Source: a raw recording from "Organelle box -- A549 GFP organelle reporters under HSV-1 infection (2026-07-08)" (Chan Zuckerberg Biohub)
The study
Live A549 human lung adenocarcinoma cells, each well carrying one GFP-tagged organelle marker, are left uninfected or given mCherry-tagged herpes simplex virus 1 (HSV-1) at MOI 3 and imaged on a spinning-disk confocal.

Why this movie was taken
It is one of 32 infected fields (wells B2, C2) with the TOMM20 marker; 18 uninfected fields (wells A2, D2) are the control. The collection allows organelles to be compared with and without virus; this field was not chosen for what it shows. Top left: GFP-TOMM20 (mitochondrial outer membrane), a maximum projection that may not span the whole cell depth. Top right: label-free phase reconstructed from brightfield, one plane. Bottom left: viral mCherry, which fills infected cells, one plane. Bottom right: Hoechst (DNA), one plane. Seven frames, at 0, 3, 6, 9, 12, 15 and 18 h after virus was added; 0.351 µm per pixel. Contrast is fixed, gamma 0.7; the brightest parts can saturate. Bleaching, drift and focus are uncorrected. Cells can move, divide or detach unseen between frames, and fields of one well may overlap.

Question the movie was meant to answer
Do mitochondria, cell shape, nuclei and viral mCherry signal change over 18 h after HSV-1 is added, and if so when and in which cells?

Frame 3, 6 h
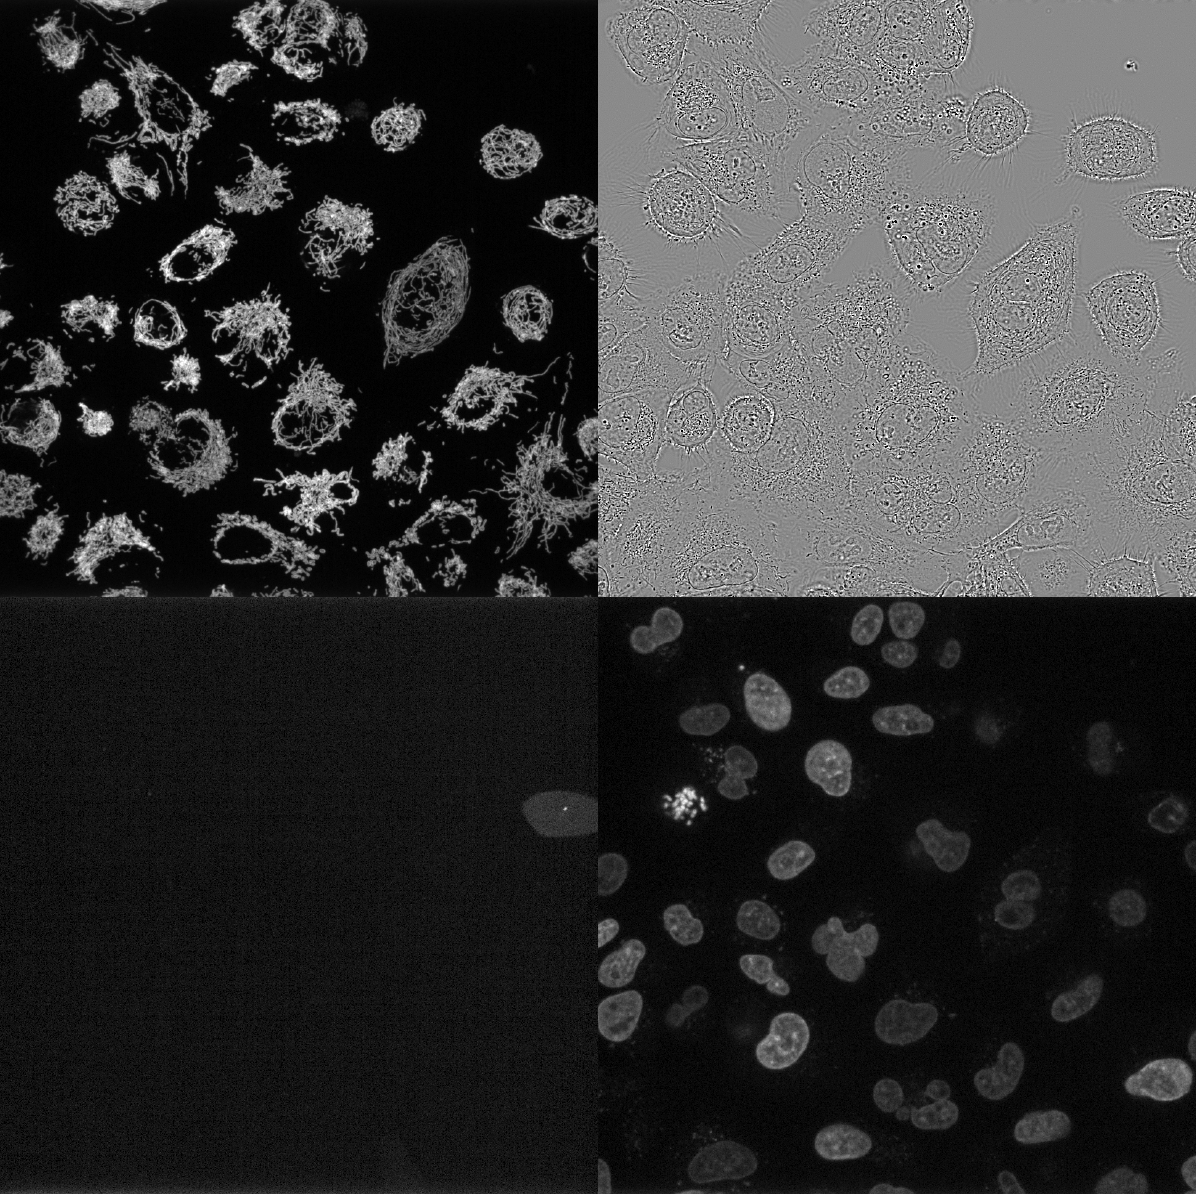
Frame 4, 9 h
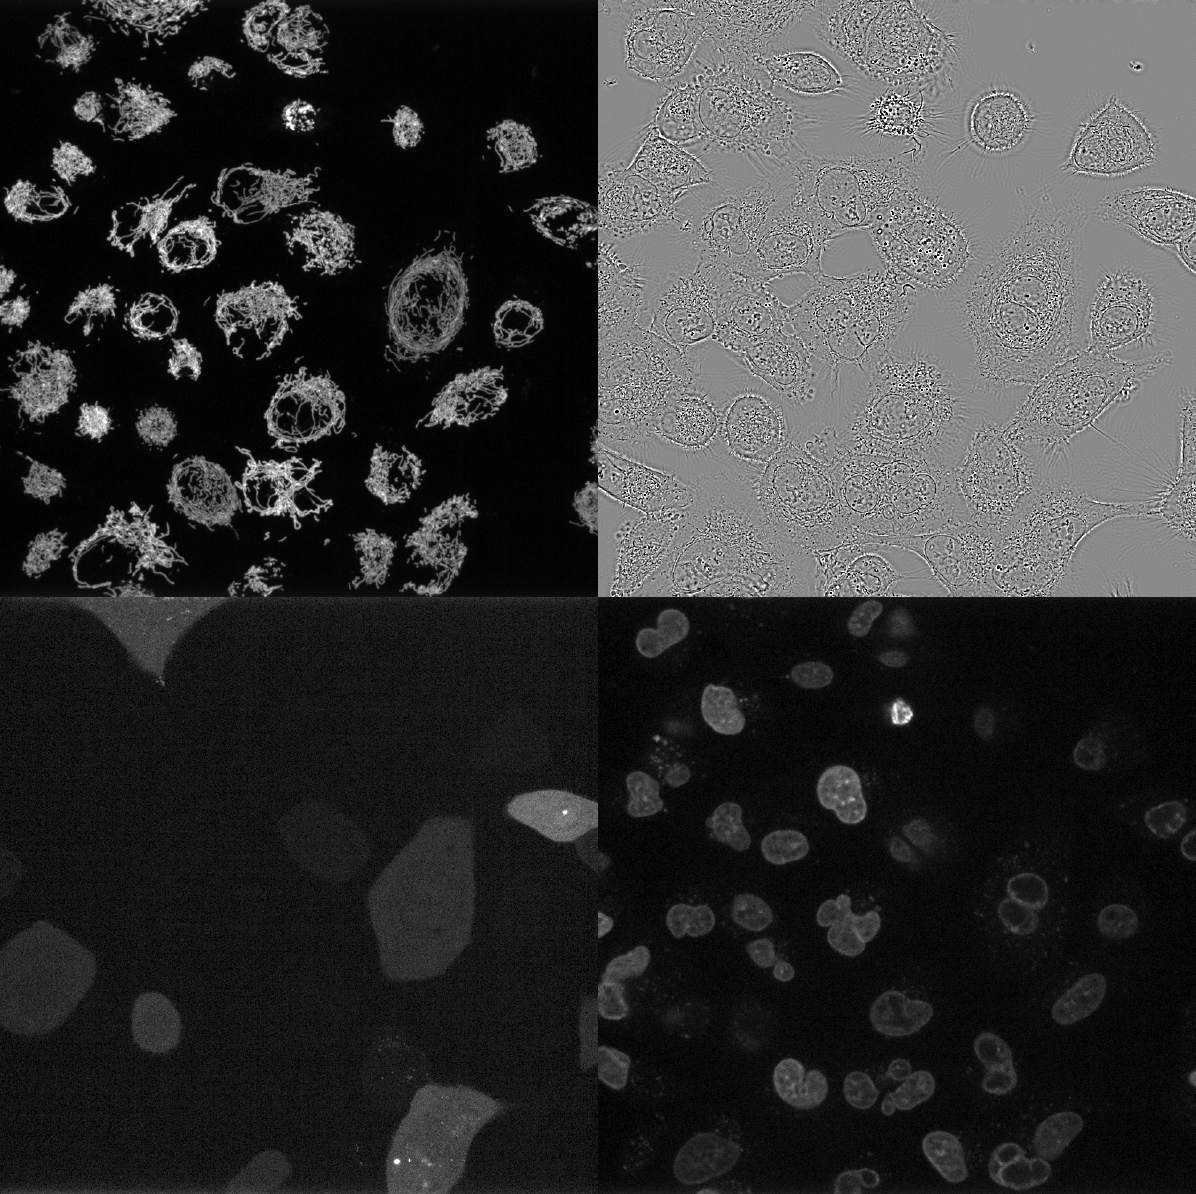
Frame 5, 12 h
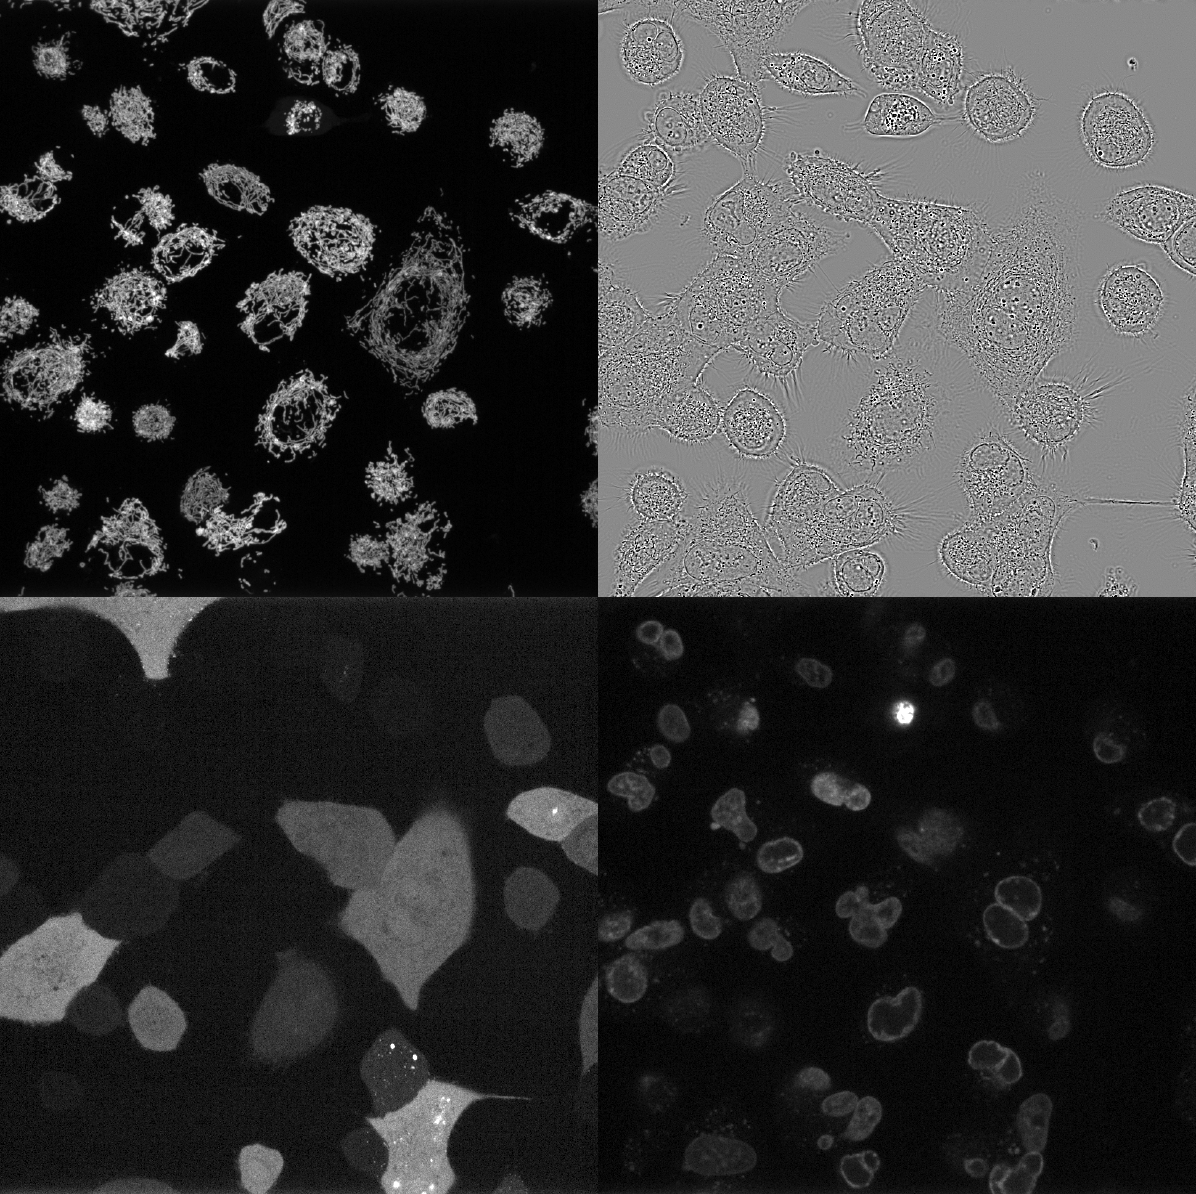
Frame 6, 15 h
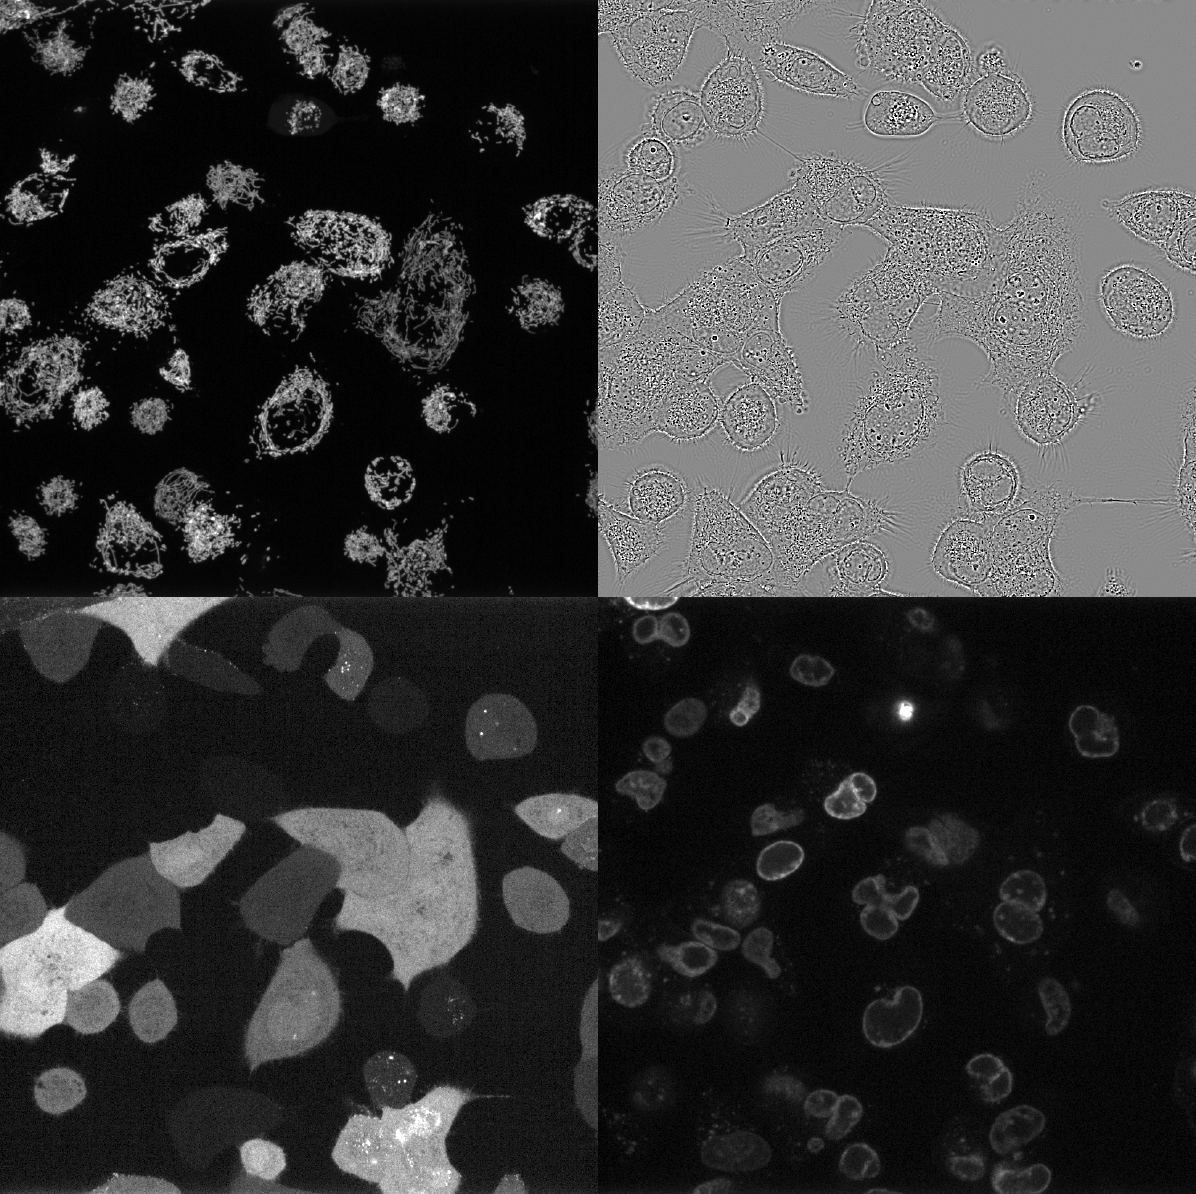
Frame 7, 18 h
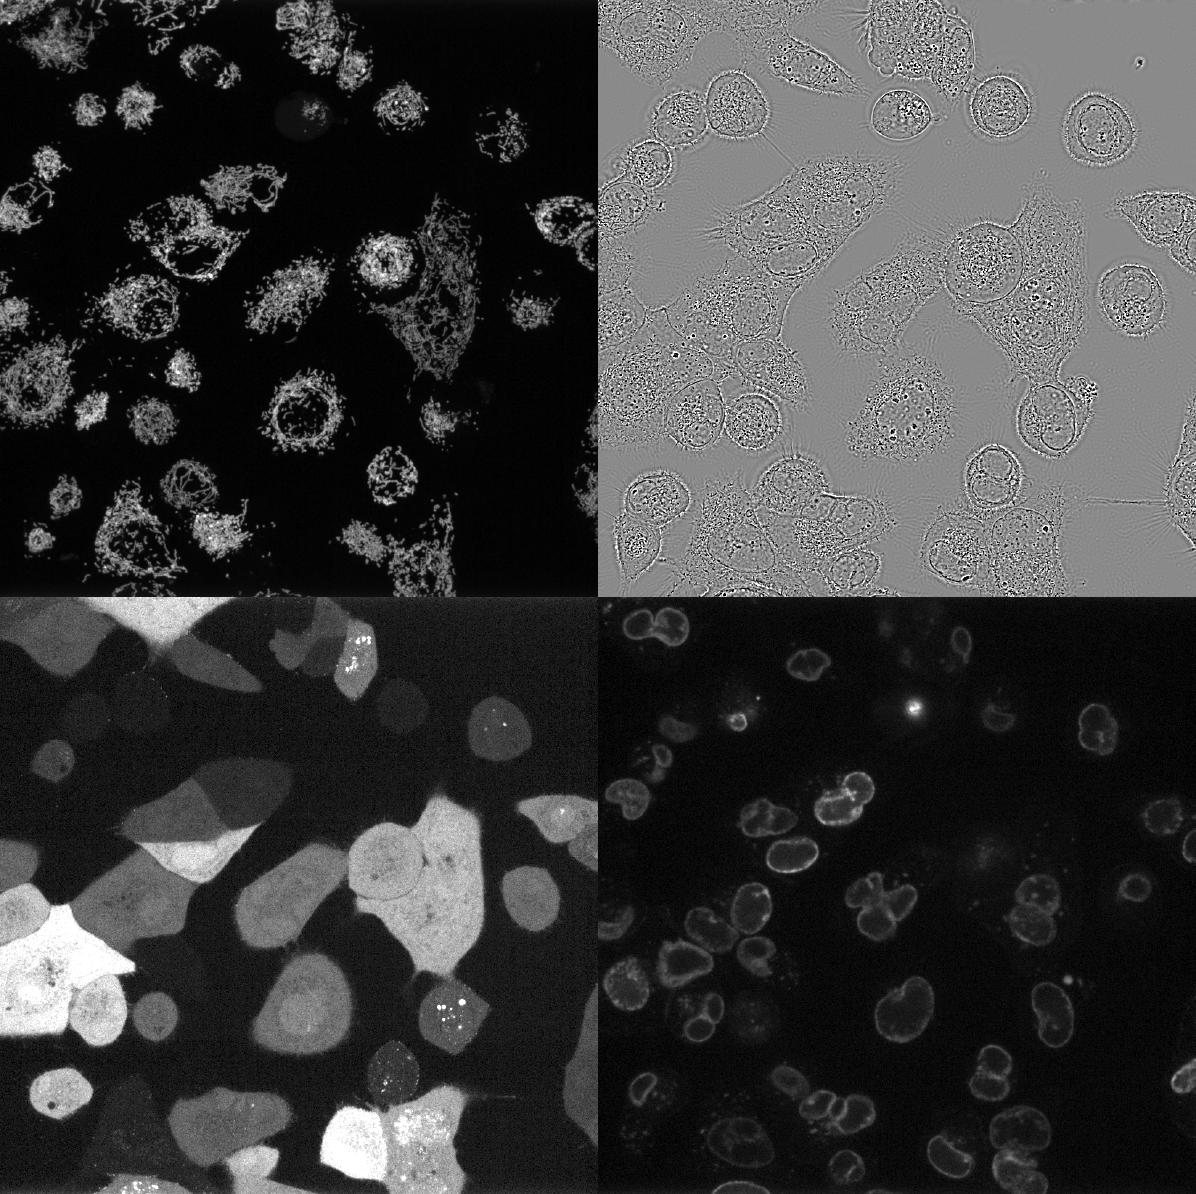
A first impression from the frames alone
Cells retract hours before they show any viral mCherry. Seen: by 6 h many cells have drawn in, leaving sharp margins or fibres, yet only two cells have detectable mCherry and several retracted cells turn positive only at 12-18 h. The notes give cell cover falling from about 86% to 68%, while uninfected fields fill in. Known: HSV-1 entry and immediate-early proteins can alter adhesion and actin. Inference: retraction may come from entry, tegument or early gene activity, or from a soluble factor acting on cells not yet infected. The delay between shape change and reporter is longer and more widespread than a simple late cytopathic effect would predict.

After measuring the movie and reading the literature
Some infected-well cells retract before viral mCherry shows
In wells given herpes simplex virus, some lung cells draw in their edges one or more 3-hour frames before the virus's red marker becomes visible in them, most likely because they are already infected and the marker shows up late.

What could not be tested comes first: these movies have no immediate-early viral marker, inactivated virus or conditioned-medium control, so the cause of retraction is inferred.

The observation holds for the cells counted. In C2_9 nine compact cells were hand-picked and followed. For five the change from spread to drawn-in is visible, with sharp spiny margins and fibres, at 3 h in one and 6 h in four. All five had no detectable mCherry in that frame (-0.7 to 0.8 grey levels; uninfected null SD 1.1, maximum 3.2) and four were clearly positive by 12 h; the fifth rose later and weakly. Two of the other four may have been narrow from the start. One of the five respread as it turned positive, so retraction is not always one-way.

In the other infected well, 9 of 11 discs on compact cells undetectable at 6 h turned positive by 15 h, two did not, in two movies. Together 16 of 20 turned clearly positive by 15 h. All three infected fields lost cover and all three uninfected fields gained it. Most loss follows 6 h, alongside mCherry, so the lead is a cell-level finding. Compact cells also exist in controls and were not counted there.

A second sign suggests early, widespread response: phase texture inside nuclei rises by 3 h in three of three infected fields and none of three controls. Texture just outside nuclei also rises slightly, and the nuclear sign was not tied to the fate of single cells, so it supports infection without proving it. Later mCherry is also weak evidence by itself, since 71-82% of cell area is positive at 18 h.

Could the data form have produced this? Phase and mCherry are single planes; the GFP projection was not used for the measurements. Retraction is seen directly in phase, with a steady empty-area texture in C2_9. Background mCherry lies near 20 grey levels, above zero, and gamma 0.7 does not hide dim signal. Nuclei of some rounded cells look faint at 6 h, so the fluorescence plane could have missed part of some cells and lengthened the apparent lag. The 3 h sampling limits the lag to one to three frames.

The likeliest account (about 75%) is ordinary infection with a late-visible reporter. Nearest is PMC7948757: ICP0 at 2-3 h, rounding as late gC appears, in fibroblasts. What is left as new is only the order relative to this archive's mCherry in A549 cells. The record reports no such result. The practical lesson is that mCherry-negative should not be read as uninfected here.

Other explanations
1) Soluble factor or inoculum component acting on cells not yet infected: about 9%. For: nuclear change is widespread at 3 h. Against: retracted and spread cells lie side by side at 6 h. Not tested. 2) Entry or tegument before viral gene expression: about 9%. Fits the early start; gradual recruitment over 9 h fits gene expression better. Not tested. 3) Handling or medium difference between wells: about 4%. Controls are not stated to be mock-inoculated. 4) Ordinary compact, mitotic, dying or newly settled cells picked by chance: about 3% as the whole explanation, but likely for single cells (F and possibly G were narrow early; a cell at 80,200 with bright Hoechst fragments was excluded; controls contain compact cells). 5) Fluorescence plane missing rounded cells, or display threshold: under 1% for the retraction itself. It could delay mCherry detection in some cells.

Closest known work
Nearest: PMC7948757 (opened). HSV-1 with eYFP-ICP0 and mCherry-gC in human fibroblasts, MOI 3 for the morphology work. ICP0 starts at 2-3 h; cells usually start to round in stage 3, when gC-mCherry appears; actin changes start in stage 2. Same: rounding follows immediate-early expression. Left as new: only that, in A549 cells with this reporter of unstated promoter, retraction leads visible mCherry by a frame or more. PMC6249643 (opened): label-free holotomography of HSV-1-GFP in HeLa, MOI 10, CPE from 8-10 h; no per-cell shape-versus-reporter order in the passages read. PMC10317221 (opened): a VP22-null, GFP-expressing virus with late translational shutoff causes no rounding in fibroblasts, so reporter and rounding can be uncoupled in the other direction. PMC5676043 (opened): single-cell variation in HSV-1 reporter expression; no shape-before-reporter result in the passages read. PMC5671993, PMC13431605, PMC10385634 (abstracts only): onset varies by more than 3 h between cells; US3 and F-actin; ICP4 and Rap1b.

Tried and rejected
An automatic per-nucleus retraction score against later mCherry gave no correlation in any field (rho -0.33 to 0.35, all p > 0.15; main field negative at every time). The score did not separate round from flat cells by eye and control D2_0 reached the highest value, so it was judged invalid, but it means there is no automatic confirmation of the hand-picked cells. Cell picking was neither blind nor exhaustive. Hoechst dimming and rim/core ratio were rejected as early markers because controls also dim and their ratio rises. No per-cell area was measured, because cells overlap at 0 h. Not run: linking 3 h nuclear texture to later mCherry in the same cell; counting compact cells in controls; whether retracted cells light up sooner than spread ones (only four spread cells followed: one positive at 12 h, three not). Literature searches on label-free prediction, contraction and nucleolar change found no match.

